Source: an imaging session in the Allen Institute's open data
# One encounter is enough: VIP interneurons on a mouse's first day with new pictures

Three minutes into its task, this mouse met a photograph it had never seen. The VIP interneurons nearest the surface of its visual cortex surged, stayed high for about twenty seconds and then settled, although the same picture kept flashing. When the picture came back a few minutes later, the surge did not. Averaged over eight new pictures, a single encounter cut these cells' activity by about half. VIP cells lying a little deeper barely changed.

VIP cells are often treated as one population that switches mode as pictures become familiar. In this one session they divided in at least two ways. Depth predicted which cells marked a first encounter. Cortical area predicted which cells grew active when the pictures paused.

## The cells and the experiment

VIP cells are inhibitory neurons named for the vasoactive intestinal peptide they make. Other work has shown that they mainly inhibit somatostatin interneurons, which inhibit pyramidal cells and also inhibit the VIP cells in return. Active VIP cells can therefore release pyramidal cells from inhibition. In the task used here, VIP cells are known to be driven by novel pictures. Familiar pictures suppress them, and their activity then ramps up whenever an expected picture is left out (Garrett et al., 2020, eLife).

The mouse, a four-month-old male, was head-fixed but free to run, and had learned to lick for water when a repeatedly flashed picture changed. Each flash lasted 250 ms and was followed by 500 ms of grey. On this day, all eight pictures were new to it. The hour held 280 changes and 159 omitted flashes, a kind of gap it had met in three earlier sessions. Five minutes of grey screen came before and after, and ten showings of a 30-second film ended the session. The mouse ran for 88% of the task. It reported 80% of the changes in the first half hour, earned its last reward at 36 minutes, and then ran on without responding.

Two-photon imaging of the calcium indicator GCaMP6f followed 58 VIP cell bodies, 16 in primary visual cortex (V1) and 42 in the neighbouring lateral area (LM). Twenty-one lay at a nominal depth of 75 µm, around the border of layers 1 and 2, and are called top cells here. The 37 deeper cells lay at 150 to 300 µm. Activity is given as ΔF/F, the fractional rise in fluorescence above rest. A flash response is the step in that signal caused by one flash.

## Top cells mark the first encounter with each picture

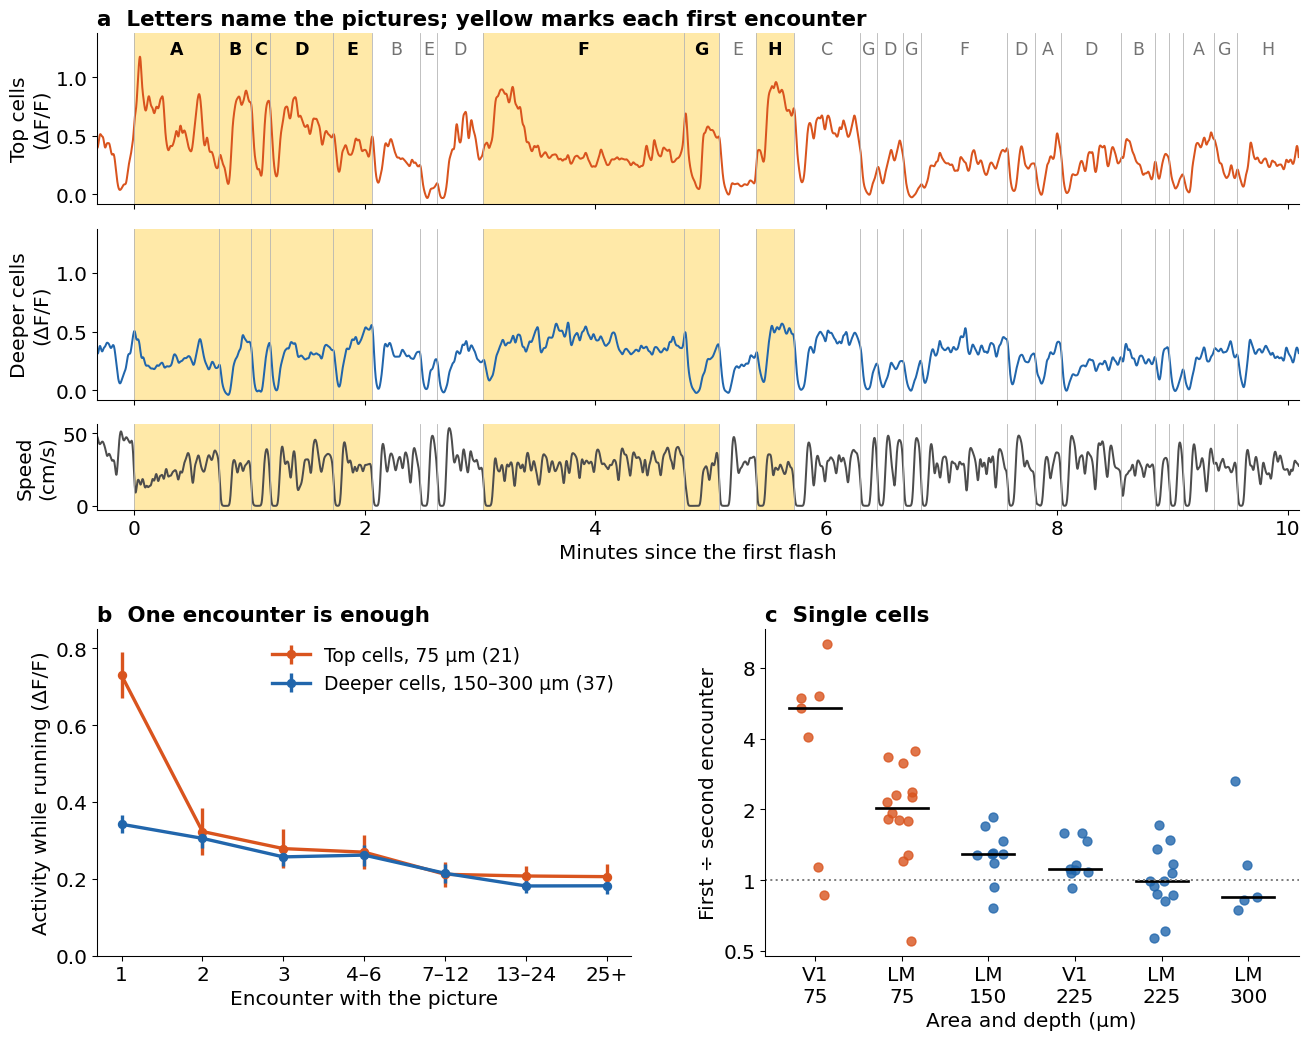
An encounter is one unbroken series of flashes of the same picture. In the early part of each first encounter, while the mouse was running, top cells averaged 0.73 ΔF/F. In the second encounter they averaged 0.32. The drop held for all eight pictures, though it ranged from about 15% to over 70%. Deeper cells went only from 0.34 to 0.31. Twelve of the 21 top cells were more than twice as active the first time, against one of the 37 deeper cells. From the second encounter onward the two groups followed nearly the same slow decline, to about 0.2 (panel b).

The surge was more than excitement at the start of the task. The last three new pictures arrived three to five and a half minutes in, after the session's opening free rewards had ended, and drove the top cells to between 0.57 and 0.89. Four returns of already seen pictures, just before and between them, averaged only 0.06 to 0.42. The next return reached 0.57, but that picture had been shown for only ten seconds before and was a favourite of the LM cells throughout.

With elapsed time, picture identity, speed and pupil size accounted for, a first encounter still added 0.36 in top cells (p < 0.001 against shuffles) and an insignificant 0.05 in deeper cells. Pupil size differed by only 1% between first and second encounters. The mouse ran somewhat more slowly in first encounters, but the effect survived at matched speeds, without licking, and in cells that were not drifting out of focus.

The surge faded at a pace that varied between pictures. In the longest first encounter, top cells fell from 0.82 at 5–20 seconds to 0.38 at 20–40 seconds, while deeper cells held steady. In the two other first encounters that lasted over half a minute, they fell by only 15 to 20% over that span. The loss outlasted a long absence. The opening picture stayed off screen for seven minutes, and on its return it evoked less than half its original activity. In LM the drop between encounters appeared for all eight pictures. In V1 it appeared for six, and came mostly from the three pictures introduced last.

Three observations limit a simple reading. Deeper cells were not blind to novelty: their response to the very first flash of a picture was 1.7 times that at the start of its second encounter. What they lacked was the sustained surge. The cells with the strongest surge also gave about six brief, large bursts later in the task, with no new picture on screen. And the day's first showing of the film, which the mouse had probably seen in earlier sessions, evoked 2.8 times the activity of later showings at the top and deeper down alike, although the mouse also ran more slowly then.

Anatomy offers a possible reason for the depth difference. In somatosensory cortex, multipolar VIP cells lie mainly in upper layer 2, whereas bipolar VIP cells spread through layers 2 and 3 (Stachniak et al., 2021, Journal of Neuroscience). Layer 1 also carries feedback and neuromodulatory fibres. My guess is that top cells receive a signal for events that merit attention, through synapses or pathways that weaken for each picture after brief exposure. This recording identifies neither the subtype nor the input.

## A third of the cells ramp during omissions, most often in V1

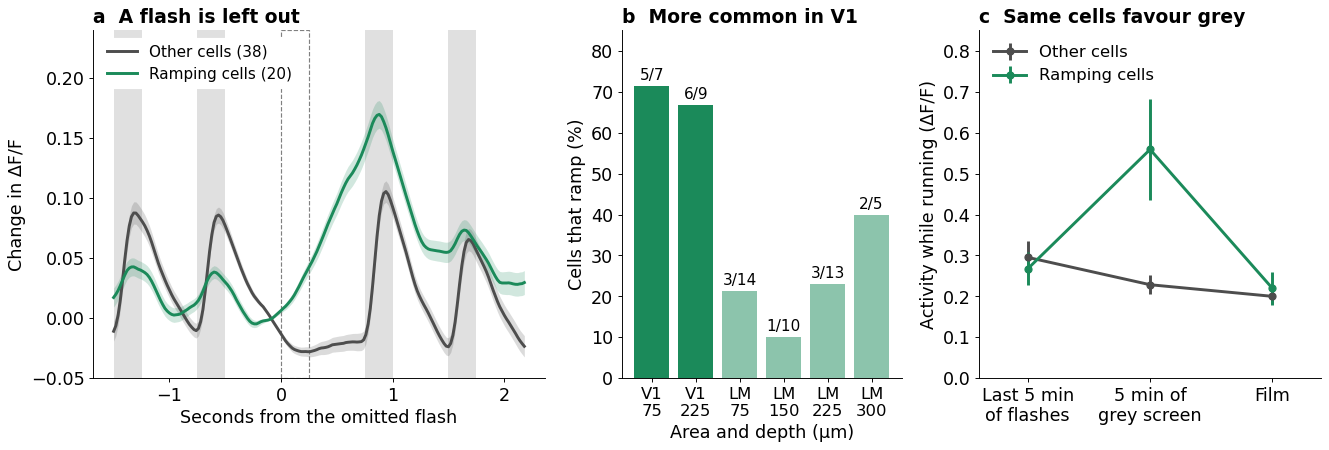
As expected with new pictures, flashes excited most cells. Fifty-two of the 58 rose after a repeated flash, many so weakly that light from surrounding fibres may contribute, and six fell. Yet the behaviour associated with familiar pictures was present too. When a flash was left out, 20 cells climbed steadily until the next one arrived (panel a, where grey bars are flashes). Their rise averaged 0.11 ΔF/F, about four times their own response to an ordinary flash. The strength of each cell's ramp was highly repeatable, correlating at 0.92 between alternate omissions.

Eleven of the 16 V1 cells ramped, against 9 of the 42 LM cells (p = 0.001), and the difference held at both depths sampled in both areas (panel b). The surrounding mesh of VIP fibres also ramped more in V1. LM cells leaned the other way, with a median flash response of 0.057 against 0.022 in V1. These are ends of a continuum. Cells that ramped more responded less to flashes (rank correlation −0.53), but 16 of the 20 ramping cells still had some flash response. The fading calcium signal from the previous flash exaggerates this trade-off by hiding weak ramps; allowing for it, up to half of all cells ramped, still mostly sparing LM. Ramping bore no clear relation to the first-encounter surge.

The ramp did not wait for the pictures to become familiar. During running it measured 0.13 in the first six minutes, while the pictures were still being introduced, dipped to 0.07 in mid-session, and was 0.17 in the final 23 minutes. New pictures therefore did not switch the whole population out of its ramping mode. A likely explanation is that each cell weighs excitation from a picture against inhibition recruited by it, and that the balance favoured excitation more in the sampled part of LM.

## Ramping cells prefer a blank screen

A ramp during a missing stimulus looks like a signal of broken expectation. The same cells' behaviour outside the task suggests something simpler. When the flashes ended for good, 19 of the 20 ramping cells became more active. Comparing only periods of running, their mean rose from 0.27 in the last five minutes of flashes to 0.56 on the grey screen, and the median cell rose 1.9-fold (panel c). They were still at 0.59 in the fifth minute, long after any flash could have been due. During the film, after its first showing, they fell back to 0.22. The other 38 cells showed no overall rise on grey, going from 0.30 to 0.23.

Across all cells, the size of the omission ramp predicted the preference for grey with a rank correlation of 0.71. It also predicted, at 0.49, which cells had preferred the grey screen before the task began. Within the task, the climb started about a quarter of a second after each picture went off, before an omission could be known, and simply continued if no picture came. Its average size did not depend on which picture was missing.

The probable mechanism is release from inhibition. VIP cells in V1 are known to be suppressed by high-contrast patterns, with contrast tuning opposite to that of somatostatin cells (Millman et al., 2020, eLife). Electrical recordings in this task likewise show firing in visual cortex ramping straight through the moment of an omission (Nitzan and Buzsáki, 2025, Science Advances). Expectation may add to the ramp, but nothing measured here requires it.

## A change doubles the response whether or not the mouse reports it

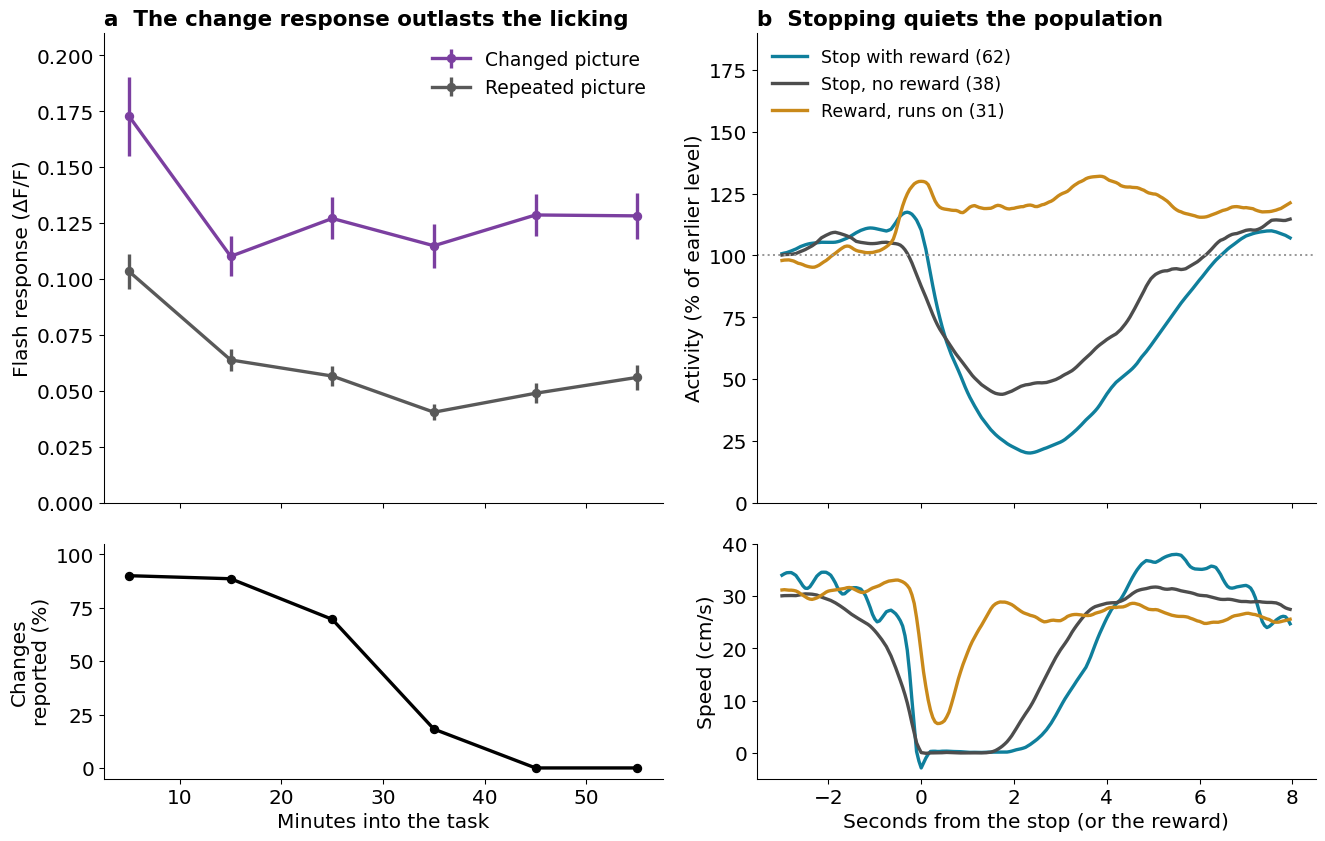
A changed picture evoked a flash response of 0.127, against 0.061 for a repeated one, and 43 of the 58 cells showed the enhancement individually. Allowing for the slow decay of the calcium signal, roughly a third of the extra response remained on the next three flashes, and activity took about five seconds to settle. Top cells were again the more sensitive group. After the first ten minutes, a change tripled their response and doubled that of deeper cells.

The mouse's loss of interest provided a natural test of what this signal means (panel a). The change response started at 0.17, lifted by the first sight of each picture, and was 0.120 between minutes 10 and 30, when the mouse reported most changes. It was 0.127 in the last 23 minutes, when the mouse reported none of 134. In the transitional period, 42 reported changes and 41 missed ones gave 0.118 and 0.120. Responses to repeats, meanwhile, halved from 0.103 in the first ten minutes to 0.050 at the end, so changes came to stand out more even as the mouse ceased to act on them. Cells whose resting brightness stayed stable showed the same pattern.

The VIP change response thus looks sensory, probably inherited from excitatory inputs that adapt to one picture and are fresh for the next. A longer pause should also refresh those inputs, and non-ramping cells did respond 1.4 times as strongly after an omission, partly because they started from a lower level. The mouse seemed to be misled by such pauses. In the first half hour, when not already licking, it licked at 52% of the flashes that followed an omission, against 12% of ordinary repeats, and at only one of 41 omissions themselves.

## The population tells the pictures apart

VIP cells are usually described as weakly tuned, and single cells here were broad: the median cell's best picture evoked only 1.7 times its average activity. But the preferences were dependable, and 53 of the 58 cells responded differently to different pictures. From the response to one flash during running, the pattern across cells identified the picture about 70% of the time in held-out encounters, even on the first flash after a change. The activity built up over successive flashes identified it 90% of the time. Chance was 12.5%, and shuffled labels gave 11 to 18%.

The two areas' preferences were nearly unrelated, correlating at about 0.1 across the eight pictures. The picture that kept the V1 cells most active kept the LM cells least active, although another picture gave the largest flash response in both. The two patches of cortex may simply have viewed different parts of the screen. Either way, a uniform broadcast could not produce this pattern. Each VIP cell probably samples a particular set of nearby excitatory cells, so that any disinhibition it supplies differs from picture to picture.

## Stopping quiets almost every cell

The deep troughs in the first figure occur where the mouse stopped to drink. Between half a second and two seconds after 62 rewarded stops, activity was down by an average of 62%, on its way to a fifth of its earlier level, and 56 of the 58 cells took part. This seems at odds with the report that reward activates VIP cells across the cortex during early learning (Szadai et al., 2022, eLife).

The stop itself explains most of the fall (panel b of the figure above). Thirty-eight stops with no licking or reward lowered activity by 50%, and 17 stops on the grey screen lowered it by 56%. After 31 rewards where the mouse slowed only briefly and ran on, there was no fall. Activity was instead slightly higher than after missed changes, an uncertain difference (p = 0.06). These rewards all came after minute 23, as the mouse was losing interest, and drew about five licks each instead of thirty.

Locomotion acted like a switch. Standing still cut the flash response from 0.062 to less than 0.02 and the omission ramp from 0.13 to almost nothing. Once the mouse exceeded 10 cm/s, further speed made no difference to the flash response (correlation 0.02). The top cells' first-encounter signal persisted during stops at a lower level, 0.26 against 0.08 on second encounters. Cholinergic input is known to excite VIP cells during running, and its withdrawal is the likely cause of the troughs. The pupil narrowed during stops as well, so movement and arousal cannot be separated here.

## Top cells fluctuate together, even across areas

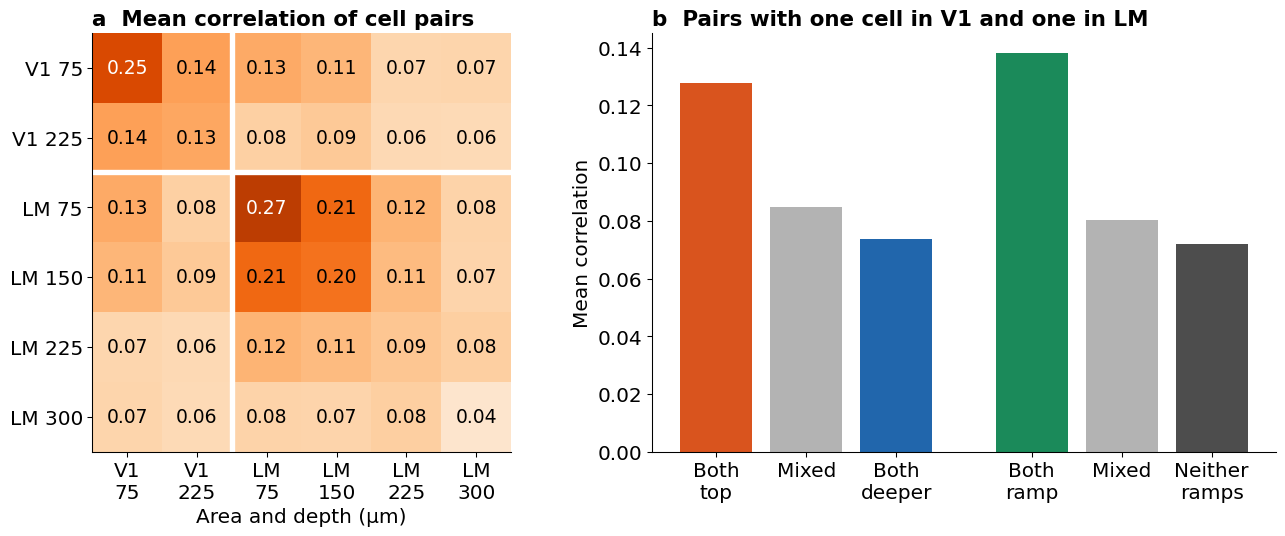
During sustained running, VIP cells still rose and fell together. Beyond the effects of picture, speed, pupil size and brain movement, pairs correlated at 0.12 on average, against zero when their traces were shifted in time. This coupling weakened steeply with depth. Within LM it was 0.27 at 75 µm, 0.20 at 150 µm, 0.09 at 225 µm and 0.04 at 300 µm, where only five cells were sampled. In V1 it fell from 0.25 to 0.13 (panel a). Noisier signals at depth did not account for the gradient.

Both divisions described above reappeared in pairs that spanned V1 and LM, which cannot share stray light or be parts of one cell (panel b). Two top cells correlated at 0.13 and two deeper cells at 0.07. Two ramping cells correlated at 0.14, against 0.08 for a ramping cell paired with a non-ramping one, even with the omissions themselves excluded. Top pairs and ramping pairs were both more strongly coupled than mixed pairs (p of about 0.001 or less against shuffled labels), whereas deeper pairs and non-ramping pairs were not. The extra coupling lay in swells lasting a few seconds and was absent from responses to single flashes. On average, a top cell in LM was more closely tied to top cells in V1 than to cells at 300 µm in its own area.

Common long-range input to the cortical surface would explain this. It would also fit the way top cells in both areas surged at first encounters, although the correlations were measured after those encounters were over. Unmeasured movements of the face or body could contribute.

## What this suggests about the circuit

In this mouse, running, or the arousal that came with it, set the overall level of VIP activity, and vision decided which cells were active. Some cells followed the pictures, others filled the gaps between them, and a more closely coupled group near the surface responded most to what had never been seen. If those top cells disinhibit pyramidal dendrites, they could open a window for plasticity lasting some tens of seconds per new picture. That is a guess, since neither pyramidal nor somatostatin cells were recorded.

The evidence comes from one animal, one patch of each area and only eight first encounters, with slow drift of the focal plane over the hour. Within those limits, it shows that the strongest novelty signal in these cells was over within about six minutes of a session that is usually treated as novel from beginning to end.

